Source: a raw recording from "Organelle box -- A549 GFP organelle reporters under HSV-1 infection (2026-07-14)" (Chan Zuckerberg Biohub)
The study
Live A549 human lung adenocarcinoma cells, each well carrying one GFP-tagged organelle marker, were left uninfected or given mCherry-tagged herpes simplex virus 1 (HSV-1) at MOI 3 and imaged on a spinning-disk confocal every 3 h.

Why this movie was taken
It is one of 32 infected fields (wells C5, D5) filmed with this marker, alongside 18 uninfected fields (A5, B5); it was not chosen for what it shows and may be uneventful. Well D5, virus added. Four panels of one field: top left, GFP-tagged PNPLA2, listed as a lipid droplet marker (maximum projection, which may not span the cells' whole depth); top right, label-free phase; bottom left, the virus's mCherry, described as filling infected cells; bottom right, Hoechst (DNA). The last three are single planes. Six frames, at 0, 3, 6, 9, 12 and 15 h after virus addition; 0.351 µm per pixel. Fluorescence is shown at fixed contrast with gamma 0.7, so the brightest parts can saturate; bleaching, drift and focus are uncorrected. Cells can move, divide or detach unseen between frames. Fields of one well may overlap and are not independent replicates.

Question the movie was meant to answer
Do the PNPLA2 signal, cell shape, viral mCherry and DNA stain change over 15 h after virus addition, and if so when, where and in which cells?

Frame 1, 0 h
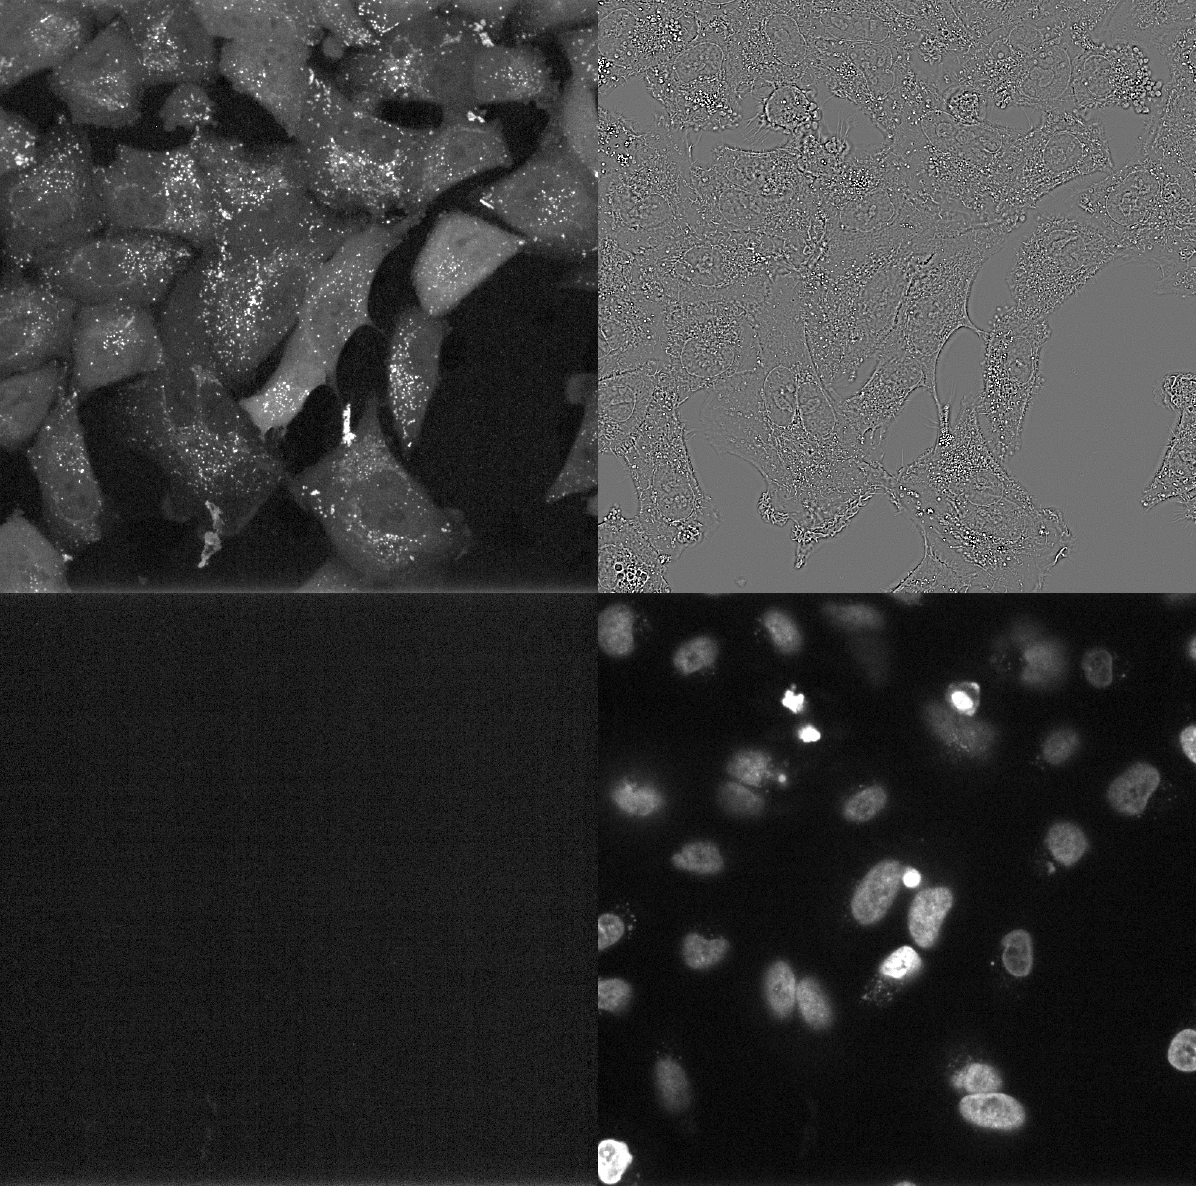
These A549 lung epithelial cells carry GFP-tagged PNPLA2 (ATGL), the lipase that starts triglyceride breakdown. It works at the surface of lipid droplets and also exists in a pool off the droplets, so moving between the two can change how fast a cell releases fatty acids. Here the cells hold many PNPLA2 puncta, often gathered beside the nucleus, over a diffuse cytoplasmic signal that differs in strength from cell to cell. The puncta are probably droplets, though no independent lipid stain confirms it.

HSV-1 has just been added. In other work, its capsids deliver DNA to the nucleus, viral genes switch on in sequence, and replication compartments push host chromatin aside while cells lose adhesion and round up. The experiment asks whether droplets and their lipase change along the way.

For now the cells show no sign of infection. Viral mCherry is at background, as expected before a genome has been expressed, although virus may already be bound or entering. Most cells are flat and spread, joined in a patchy sheet with open gaps, and most nuclei are smooth ovals. A few compact, intensely Hoechst-bright bodies, some matching rounded, blebbed cells in phase, are probably dying cells or remnants. They are present at the start, so the virus is unlikely to have caused them.

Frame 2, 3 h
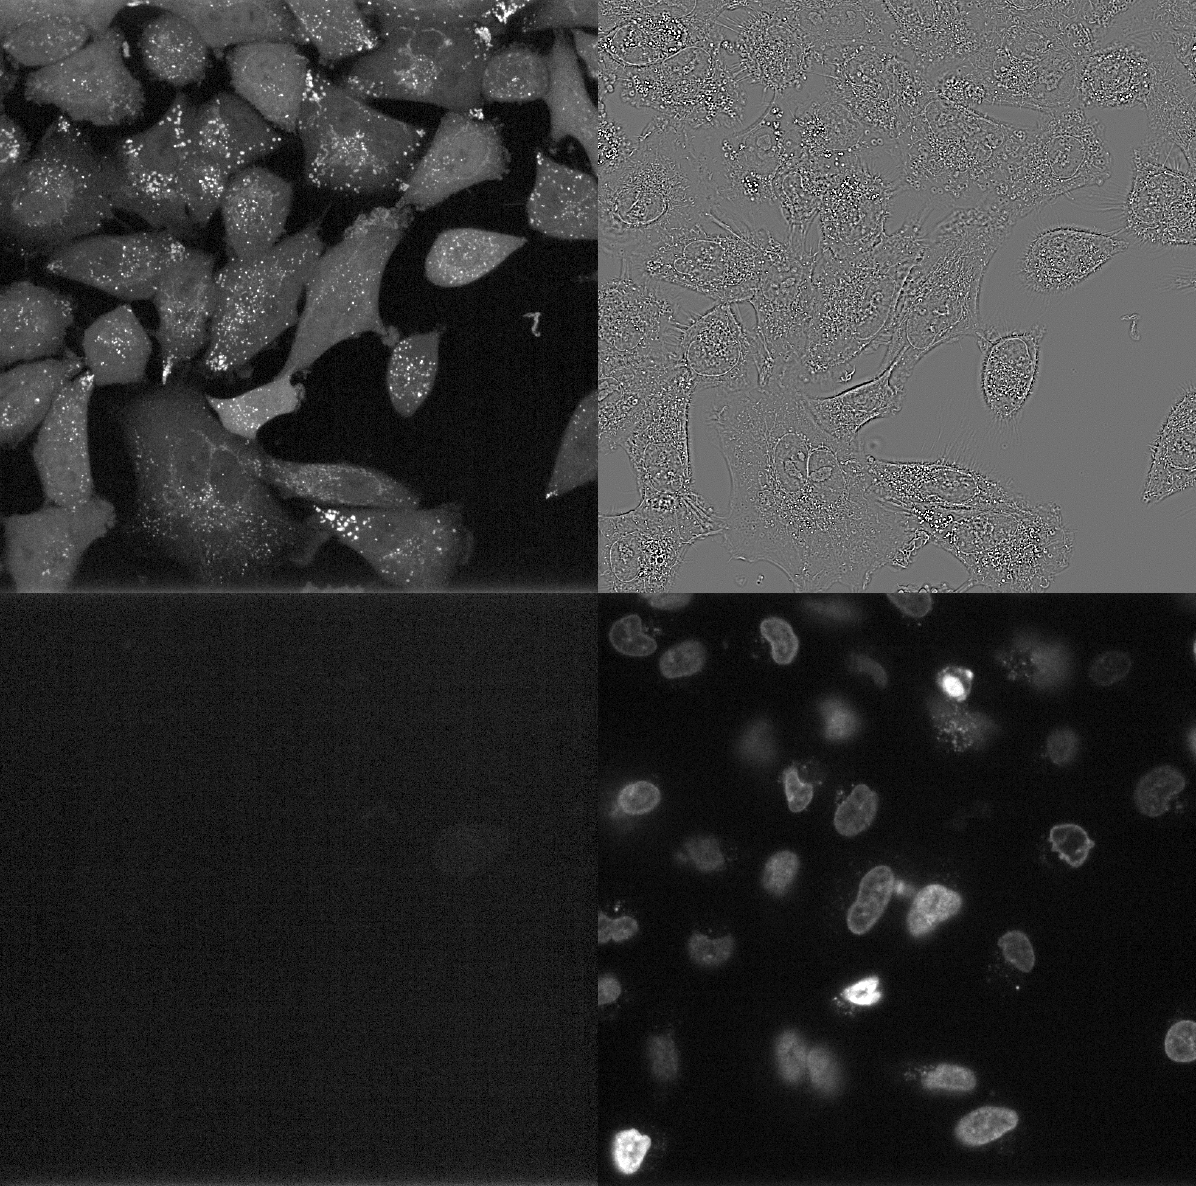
Infection has probably become visible in one cell. The PNPLA2-bright cell at the edge of the open gap has just detectable viral mCherry, suggesting a viral genome there is being expressed. Bleed-through is unlikely, since the cell was similarly GFP-bright at 0 h without it. Its nucleus was evenly stained; now Hoechst marks a thin, bumpy rim around a dark interior. This fits the chromatin displacement that growing HSV-1 replication compartments cause in other work, though early apoptosis can also push chromatin to the rim. The cell has also pulled in to a compact teardrop.

Its neighbour below and several others have narrowed or rounded too, widening gaps, but without clear mCherry. They could be infected below detection or simply moving. Sharper rims on other nuclei may partly reflect focus.

PNPLA2 puncta persist, coarser in some cells, with no shared shift yet. Two of the condensed DNA bodies are gone, probably shed remnants.

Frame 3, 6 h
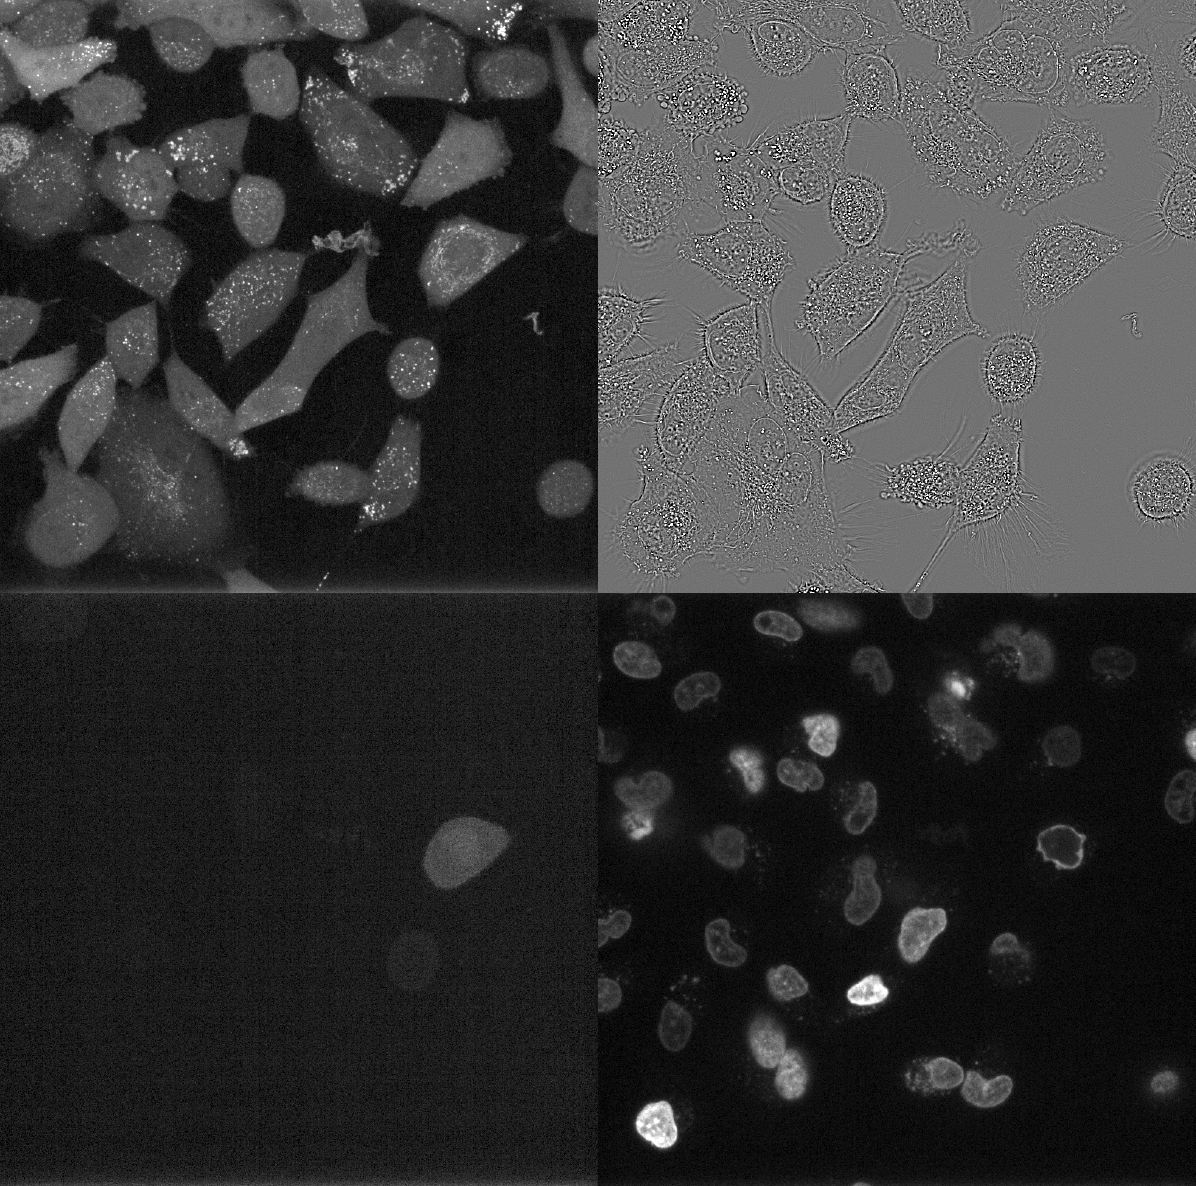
Infection is advancing in the first cell: its mCherry has risen strongly and fills both nucleus and cytoplasm, already about 1.4 times stronger over the nucleus, while its chromatin is an even thinner rim around a wider dark interior. Continued expression in a nucleus that has grown by about a fifth favours growing replication compartments over apoptosis. The cell has also broadened again, so its earlier compaction was not steady rounding. Its PNPLA2 has shifted from scattered puncta to a fine network around the nucleus, perhaps lipase moving onto ER or mitochondrial membranes, though no second marker identifies them. Uninfected cells sometimes show a fainter perinuclear mesh, so this pattern alone is not a mark of infection.

The neighbour below, suspected at 3 h, now has faint mCherry; it has rounded up but keeps coarse PNPLA2 puncta. A PNPLA2-dim oval cell at the upper left is equally faint, and a compact cell near the centre is barely above background.

Across the sheet, cells have retracted and narrowed, some trailing thin retraction fibres. Cell cover has fallen from about 71% at 0 h to 52%, although most cells lack detectable mCherry. In two uninfected fields the cells spread and closed their gaps over the same time, so the loss of adhesion probably belongs to the infection; at MOI 3 many cells may be infected before their reporter is visible.

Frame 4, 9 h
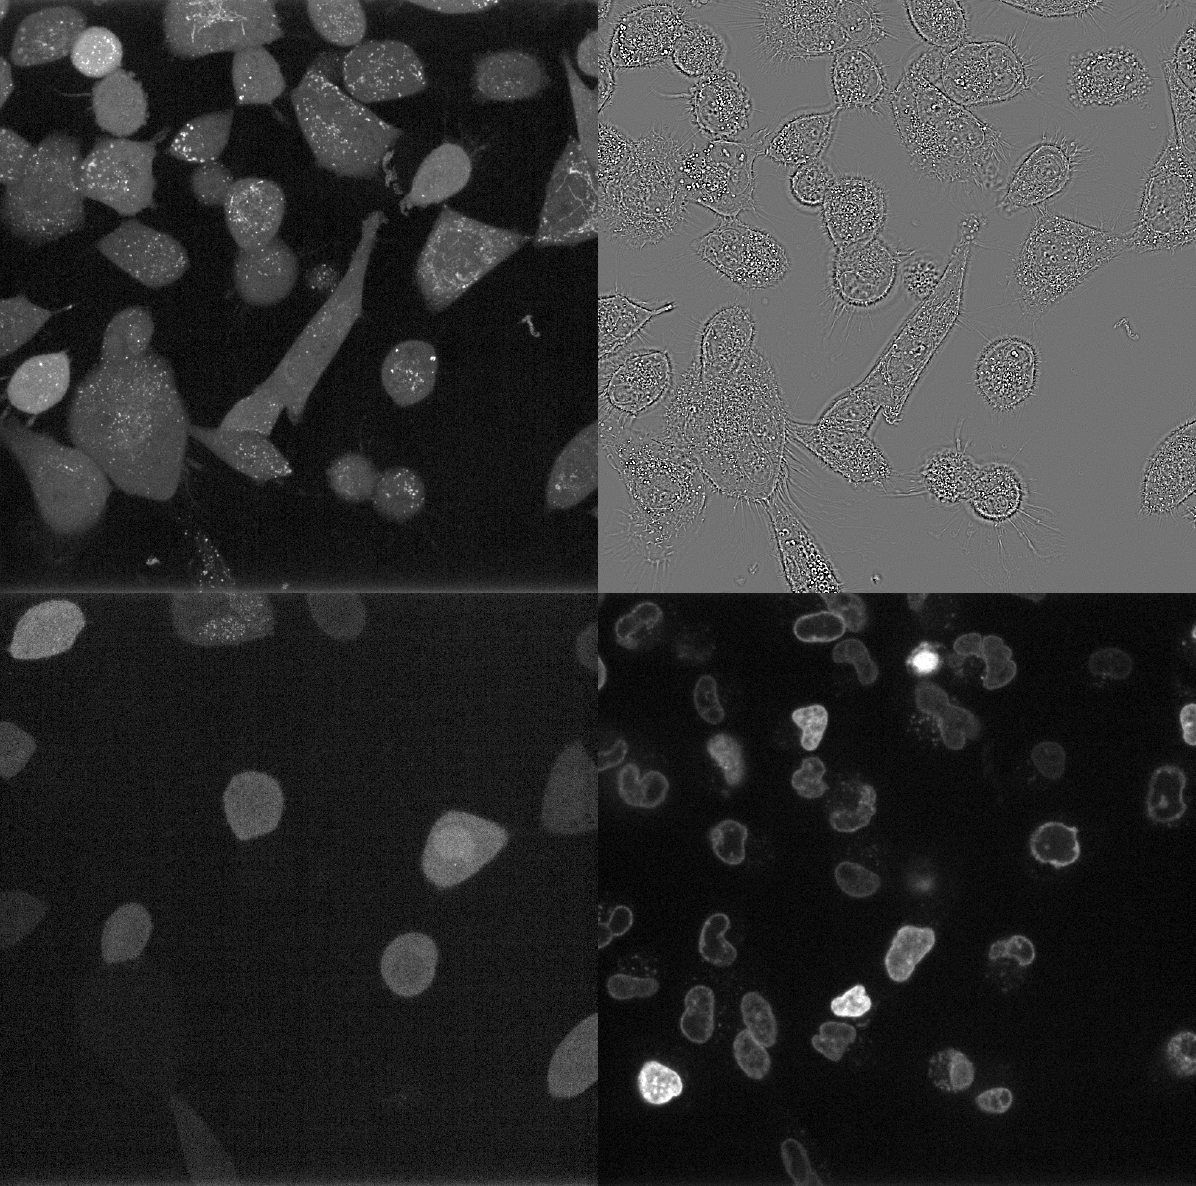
Viral gene expression has spread from about four cells to about a dozen. Near-synchronous onset at scattered sites suggests the original inoculum reaching expression at different times, more than spread from the first cell; in other work onset differs by more than 3 h between cells even at higher MOI (PMC5671993). PNPLA2-bright cells without mCherry argue against bleed-through.

The first cell's mCherry has brightened with the same nuclear excess as at 6 h, within a rounder chromatin rim, consistent with an enlarged replication compartment. Several newly positive cells also show hollow or patchy chromatin, linking this change to infection, and a few negative cells show it more weakly, perhaps because it precedes a visible reporter.

PNPLA2 responses differ most in two positive cells, at the top and right edges, where long bright threads now run beside and across the nuclei. Uninfected fields examined show nothing like them; elongated mitochondria, seen in HSV-1 infection in other work (PMC7948757), are one candidate. The first cell's own network looks clumpier, and its neighbour stays round while its puncta gather into short chains.

The large cell, barely mCherry-positive, now encloses three nuclei instead of two. A spindle cell that lay against it at 6 h is no longer separate, so the two may have fused, or one may overlie the other.

Rounding and retraction continue, but the now-round pair near the bottom lacks clear mCherry, so shape alone does not identify infection.

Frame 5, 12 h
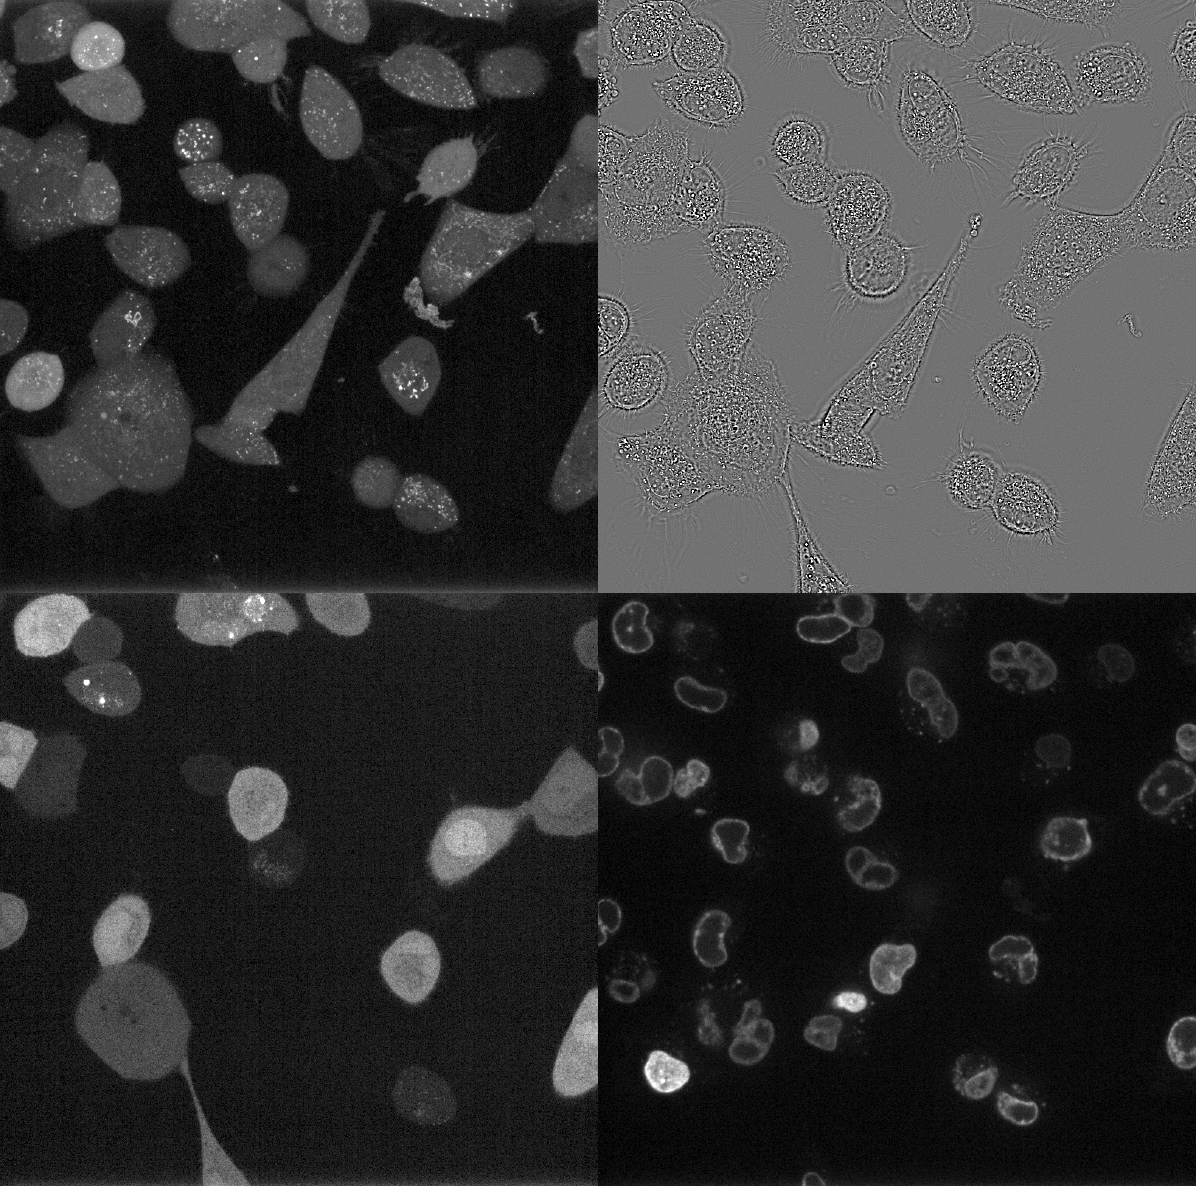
Infection is deepening in cells that were already positive and starting in more. Earlier positives have brightened, and faint mCherry now appears in several neighbours. One of the bottom round pair has become weakly positive, so its rounding preceded detectable expression. The large multinucleate cell has filled evenly with mCherry, which suggests that its three nuclei share one cytoplasm, yet it keeps a sharp boundary with its brighter neighbour, arguing against fusion between them. The late positives could be slow first infections or early spread; 3 h sampling cannot decide.

The first cell's mCherry is now more concentrated in a distinct nuclear disc, about 1.7 times its cytoplasmic level, and the cell above the large one also has a brighter nuclear region. Both fit replication compartments, though what retains mCherry there is unknown.

The long PNPLA2 threads have gone from the cell at the top edge, and the positive cell now at the right edge shows puncta, so the threads seem short-lived. In the cell above the large one and in the first cell's neighbour PNPLA2 has gathered into coarse, bright clusters, perhaps as droplets grow or cluster. But a newly rounded cell without mCherry also has coarse puncta, so this is not specific to visible infection. Some cells contain bright mCherry puncta, possibly lysosomal.

The elongated cell and several others remain negative. An oval cell at the left is among them, although its chromatin has already moved to a rim.

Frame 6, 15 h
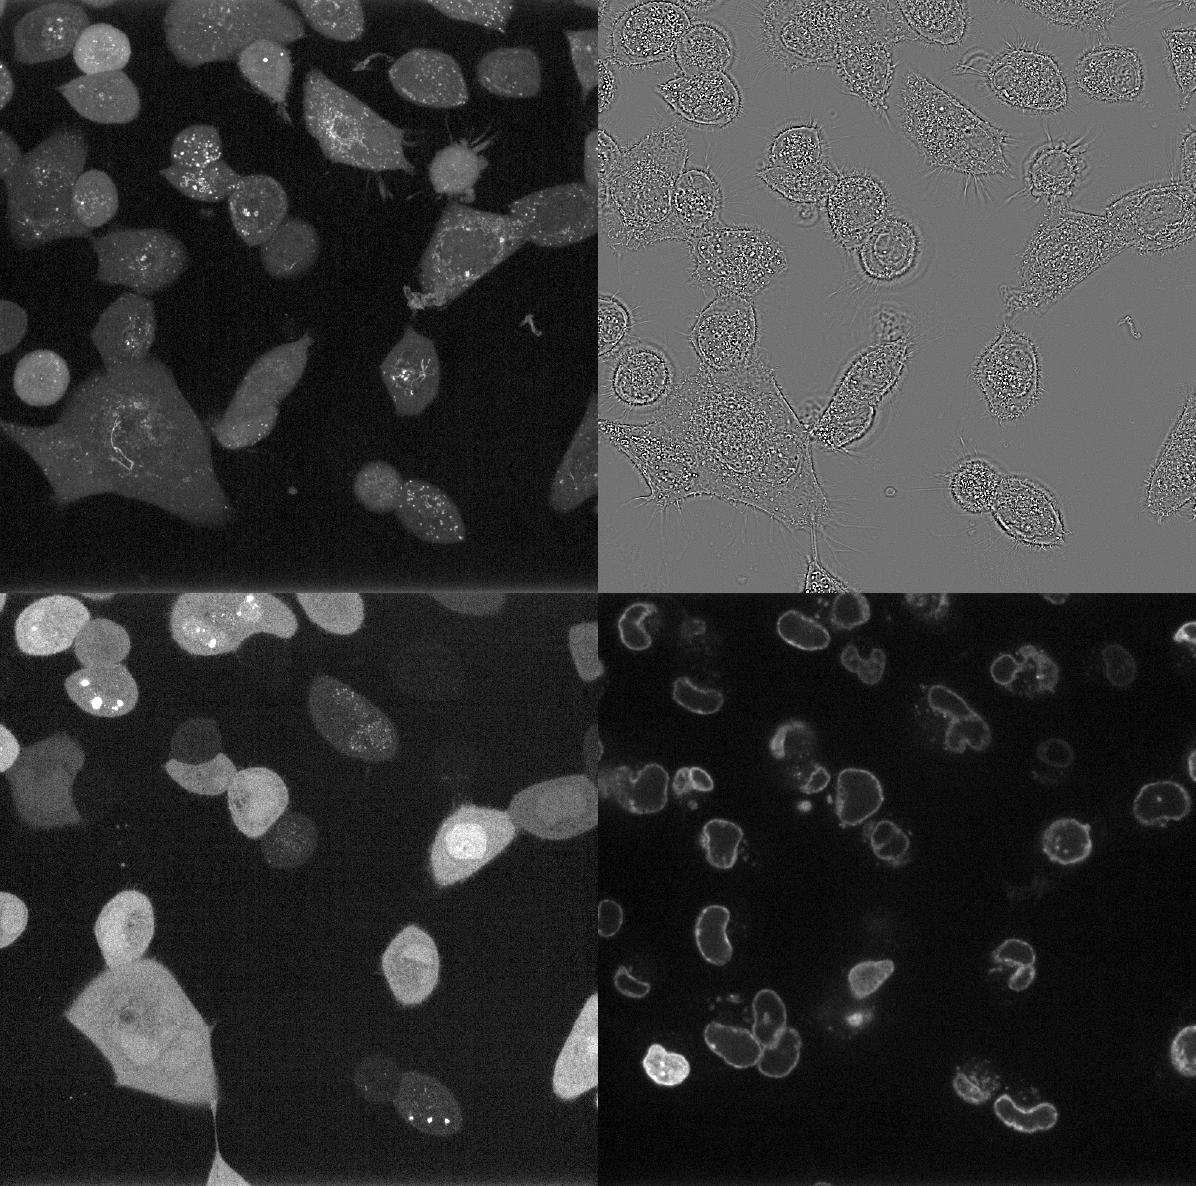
Infection has now deepened across much of the field: about three quarters of the cells are positive, with the largest change in the multinucleate cell. Its mCherry has risen steeply, and its three nuclei have drawn together as larger ovals with thin chromatin rims, one of them enriched in mCherry. Growing replication compartments would explain this. The cell has spread into an angular shape, so late infection need not mean rounding, and the sheet as a whole has stopped losing cover. Its left neighbour stays negative, without sign of fusion between those two.

PNPLA2 in the multinucleate cell has changed from fine puncta to threads beside and over the nuclei, one about 20 µm long. The first cell's neighbour shows threads beside its remaining clusters, and the newly positive upper-central cell has a perinuclear network. These resemble the short-lived threads seen at 9 h in other cells. Some lipase may be moving onto elongated membranes, or droplets may be aligning; other positive cells keep puncta.

One of the small central pair has brightened sharply beside its faint partner. The elongated cell has retracted but remains mCherry-negative with evenly stained chromatin. Yet a round and an oval negative cell at the left have hollow nuclei, so chromatin displacement may begin before the reporter can be seen, and neither shape nor chromatin alone tells which cells express it.

